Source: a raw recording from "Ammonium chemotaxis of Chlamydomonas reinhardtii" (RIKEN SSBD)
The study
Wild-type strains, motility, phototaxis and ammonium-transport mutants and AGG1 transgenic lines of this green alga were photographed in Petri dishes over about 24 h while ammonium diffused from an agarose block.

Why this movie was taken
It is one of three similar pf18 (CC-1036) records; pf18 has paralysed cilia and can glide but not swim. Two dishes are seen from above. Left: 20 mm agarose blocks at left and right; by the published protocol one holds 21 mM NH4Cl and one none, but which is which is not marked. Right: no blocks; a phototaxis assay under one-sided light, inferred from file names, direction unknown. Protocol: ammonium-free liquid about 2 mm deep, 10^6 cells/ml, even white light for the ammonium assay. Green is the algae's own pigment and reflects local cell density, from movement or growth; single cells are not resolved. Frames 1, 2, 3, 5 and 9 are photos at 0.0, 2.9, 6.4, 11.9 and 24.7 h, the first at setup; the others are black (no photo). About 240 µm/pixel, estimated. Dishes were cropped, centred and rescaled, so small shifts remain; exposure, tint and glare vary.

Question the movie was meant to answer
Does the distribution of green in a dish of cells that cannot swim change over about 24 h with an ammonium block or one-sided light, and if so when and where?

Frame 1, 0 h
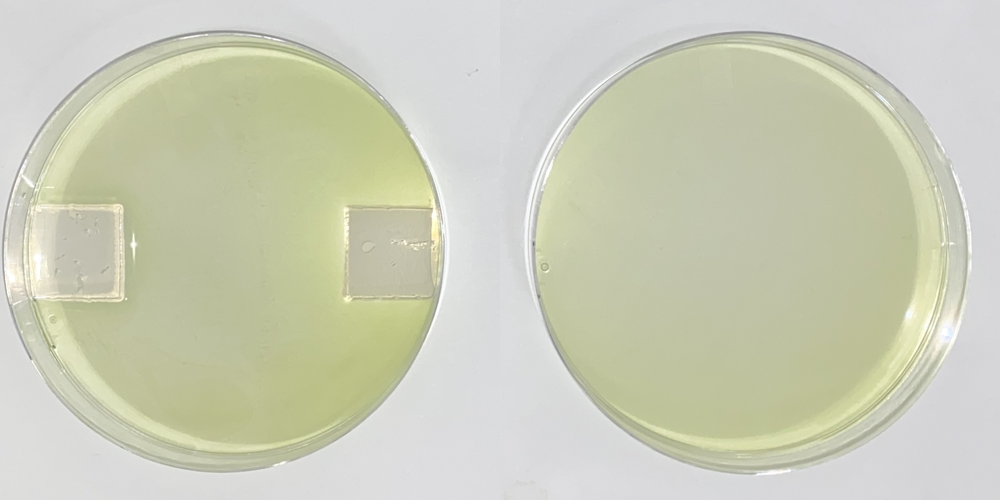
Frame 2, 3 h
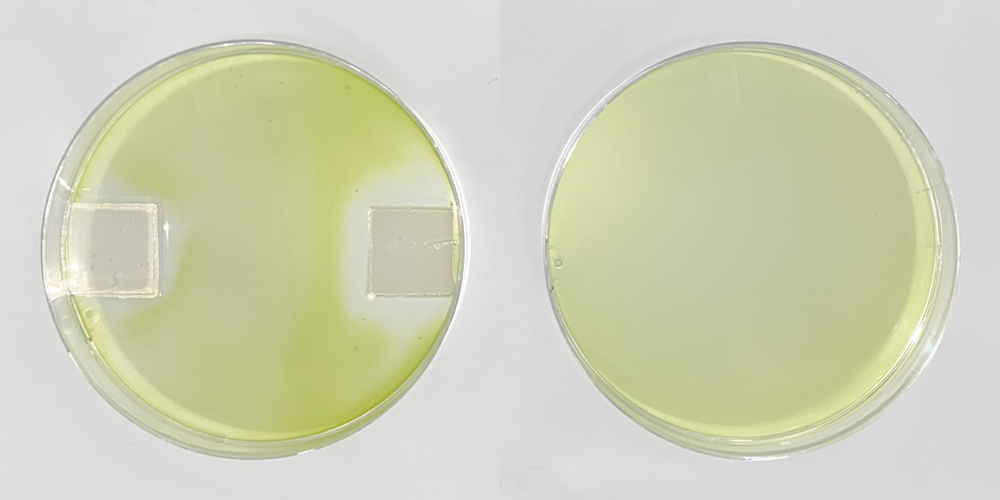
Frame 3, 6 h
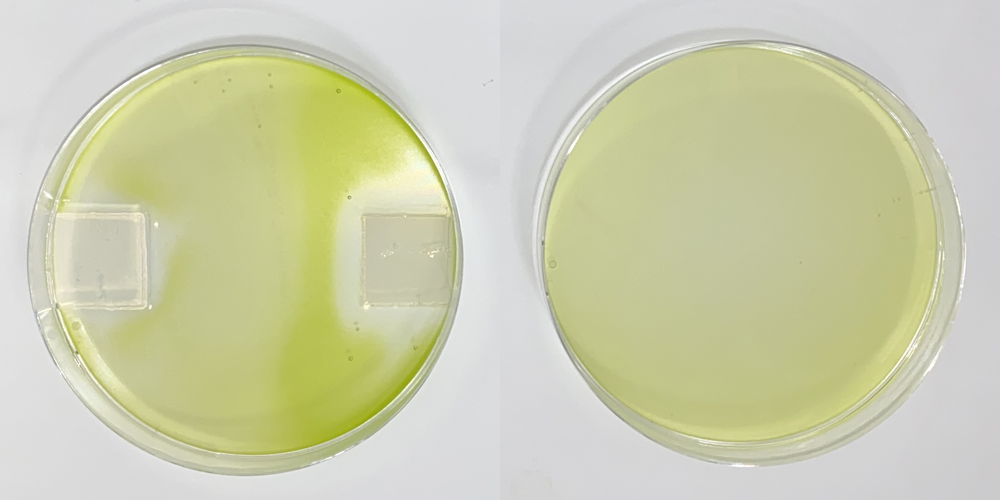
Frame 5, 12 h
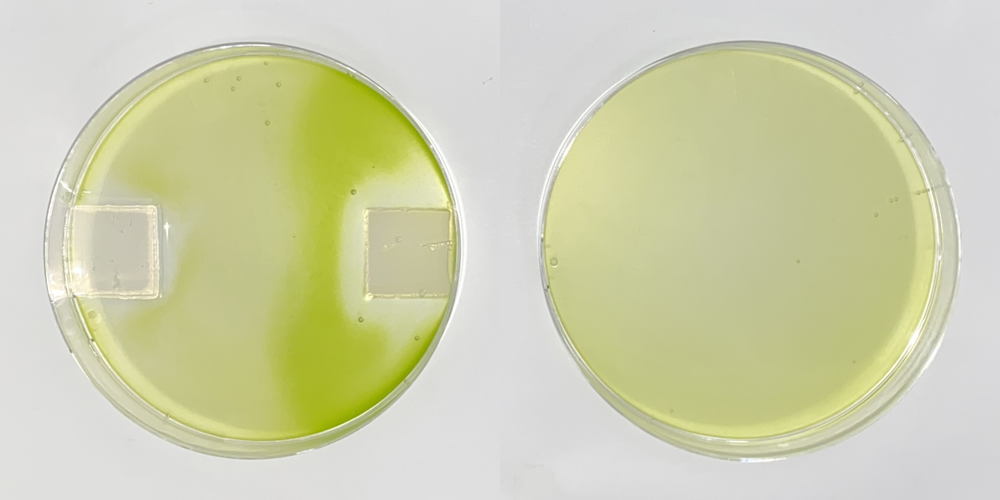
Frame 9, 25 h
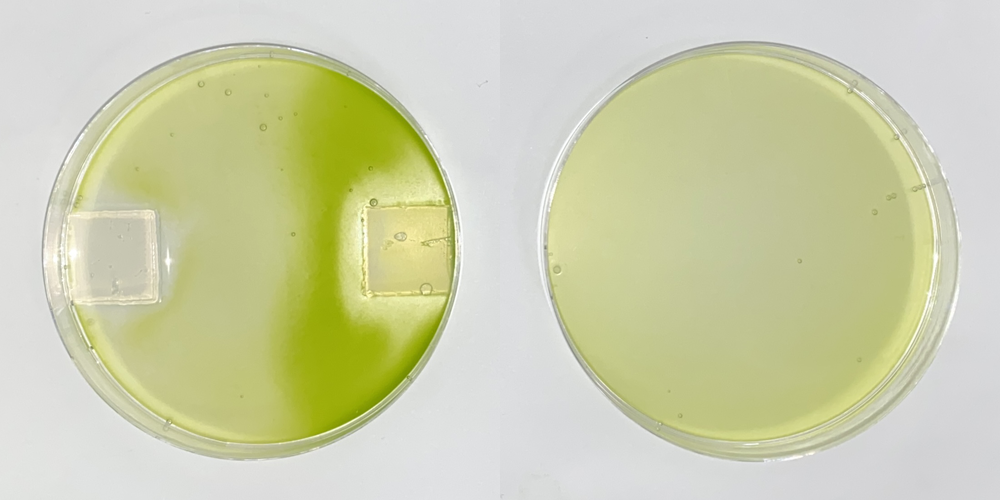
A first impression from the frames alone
Cells that cannot swim are cleared from around both blocks within 3 h, with clear zones shaped more like outflow than equal-distance repulsion. Seen: at 0 h pigment reaches both blocks; by 3 h each block sits in a pigment-poor zone. The right zone is about 6 mm deep in front of the block but 10 mm or more at its sides, with lobes reaching toward the wall. The left zone is smaller and flanked by two roughly mirror-image streaks. Inference: repulsion or diffusiophoresis set by distance from the block should give a margin nearly parallel to the block outline. Flank lobes and paired streaks fit better with a weak density current leaving the agarose, guided by the wall, with rolls at the block corners. The pf18 cells would then act as flow tracers. If so, wild-type ammonium assays in the same dishes include transport that is not behaviour. Dish tilt or disturbance when the blocks were placed could also contribute.

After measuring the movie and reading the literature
Non-swimming algae are cleared around gel blocks
In five of five dishes of algae that cannot swim, the first photo taken hours after setup shows a pale patch around both gel blocks, one of which should hold no ammonium; a weak current from the blocks is the likeliest cause but nobody has seen it flow.

Untested first: no flow, bead, dead-cell or block-temperature test exists in this dataset, there is no photo between setup and about 2.3-2.9 h, and no swimming strain could be opened. The clearing is seen; its cause is inferred.

Algae with paralysed cilia should sink and stay put, apart from slow gliding. At setup green reaches both blocks; by 2.9 h each stands in a pale zone. Pigment close to the blocks, relative to the no-block dish, fell from 1.5-2.5 to 0.4-0.7. By eye this recurs at 10 of 10 blocks in 5 of 5 dishes, three pf18 and two pf14. Measured against the no-block dish it holds in 8 of 10; both pf14 11/11 blocks fail that test, though pigment near them is below that farther out in their own dish. No zone exists at setup in 4 of 4 dishes. Single photos, not averages or projections, show it; cropping and rescaling cannot make a pale ring, although they limit edge positions to the mm level.

The described shape is right for this movie: right zone 5.8 mm in front and about 10 mm at the flanks, a ratio of 1.6-1.9 at three thresholds, left zone about 5 mm with mirror streaks. Diffusion with a wall gives about 0.9-1.1. But the lobes are not general: both flanks are long in 2 of 10 blocks, one in a third, all right-hand pf18 blocks; pf14 11/22 margins are nearly parallel to the block.

The best account is a weak density current spreading from the blocks while cells settle (60%). Blocks were stored at 4 C, which could act at both, and NH4Cl could add on one side. Estimates allow 6 mm in minutes, comparable with settling. PMC5321755, opened, demonstrates this with beads and a loaded gel. The source paper's dye diffusivity, 32 times the published value with flow assumed zero, is compatible with flow.

Measurements against: a brief pulse predicts fixed fronts, yet 4 of 10 held within 0.7 mm, 4 receded and 2 (pf14 11/11) advanced; a rim of displaced pigment is absent at several blocks; mirror symmetry is weak (0.39) at one block. Handling, diffusiophoresis from a shared solute and gliding remain possible.

The source paper uses these strains as non-responding controls and does not discuss the zones in its text, though its figures probably show them. Its index samples about 1 cm round the blocks, so passive clearing may enter it. The reported wild-type CI of 16 at 24 h reflects gathering at the source, opposite to this clearing, so the main conclusion is not threatened. What is new is small: a known gel-current pattern, probably, in a chemotaxis assay.

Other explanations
1. Diffusiophoresis or diffusio-osmosis (about 15%). For: near-parallel margins in pf14 11/22, wider pf18 right zones, advancing pf14 11/11 fronts. Against: the block without ammonium clears too; rough reach 1.7 mm in 2.9 h v 3-6 mm seen; main-right flanks. A solute shared by both blocks is not excluded.
2. Handling, tilt, sloshing or block placement (about 15%). For: lopsided zones and swirls already in the pf18 11/23 setup photo; mirror r only 0.39 at its right block. Against: 10 of 10 blocks, no zone just after placement in 4 of 4.
3. Directed gliding away from agarose (about 5%). For: needs only about 0.6 um/s; pf18 can glide. Against: both blocks; block-specific streaks and cusp.
4. Death or bleaching near agarose (<5%). Against: within 3 h, rims in some dishes; not excluded by mass balance, which is inconclusive.
5. Meniscus, glare or crop/rescale (<3% for the zone). Against: absent at setup, mm-wide with streaks.

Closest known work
PMC5321755 (opened, passages) is nearest. Same: a solute-loaded gel in a thin chamber (1.3 mm in simulation) drives floor flow away from the gel, carries settling particles outward and leaves them heaped at 4-10 mm within about an hour. Differs: polystyrene tracers, reactive surface, far higher solute, flow observed. Left as new: only that a comparable clearing appears round both blocks of an algal ammonium assay; the mechanism there is inferred.
PMC10319813 (opened): source paper, same assay; does not discuss the zones.
PMC11621555 (opened, passages): later lane assay called flow-free; pf18 response reduced; no clear zone in passages read.
PMC11924236 (not opened, abstract opening): theory of solutal buoyancy flow. PMC8836060 (not opened, abstract opening): limits of Campylobacter chemotaxis assays.

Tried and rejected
Meniscus/exposure artefact: rejected with setup photos and, for 8 of 10 blocks, the no-block dish. Wall-guided diffusion alone: rejected for main right, not for pf14. Ammonium-specific repulsion as sole cause: rejected, both blocks clear. Outflow shape as a general feature: dropped, 2-3 of 10 blocks. 'Front edge then stops' as a general feature: dropped, 4 of 10 fronts. Displaced-pigment rim: inconsistent. The no-block dish is not perfectly even (5-95% of a central band 0.81-1.70 of centre, edge brightening included), so ratios near 1 are uninformative; cleared values of 0.38-0.75 lie below that range. Persistent current over 24 h: no evidence. Searches for such a zone in an algal block assay found none.

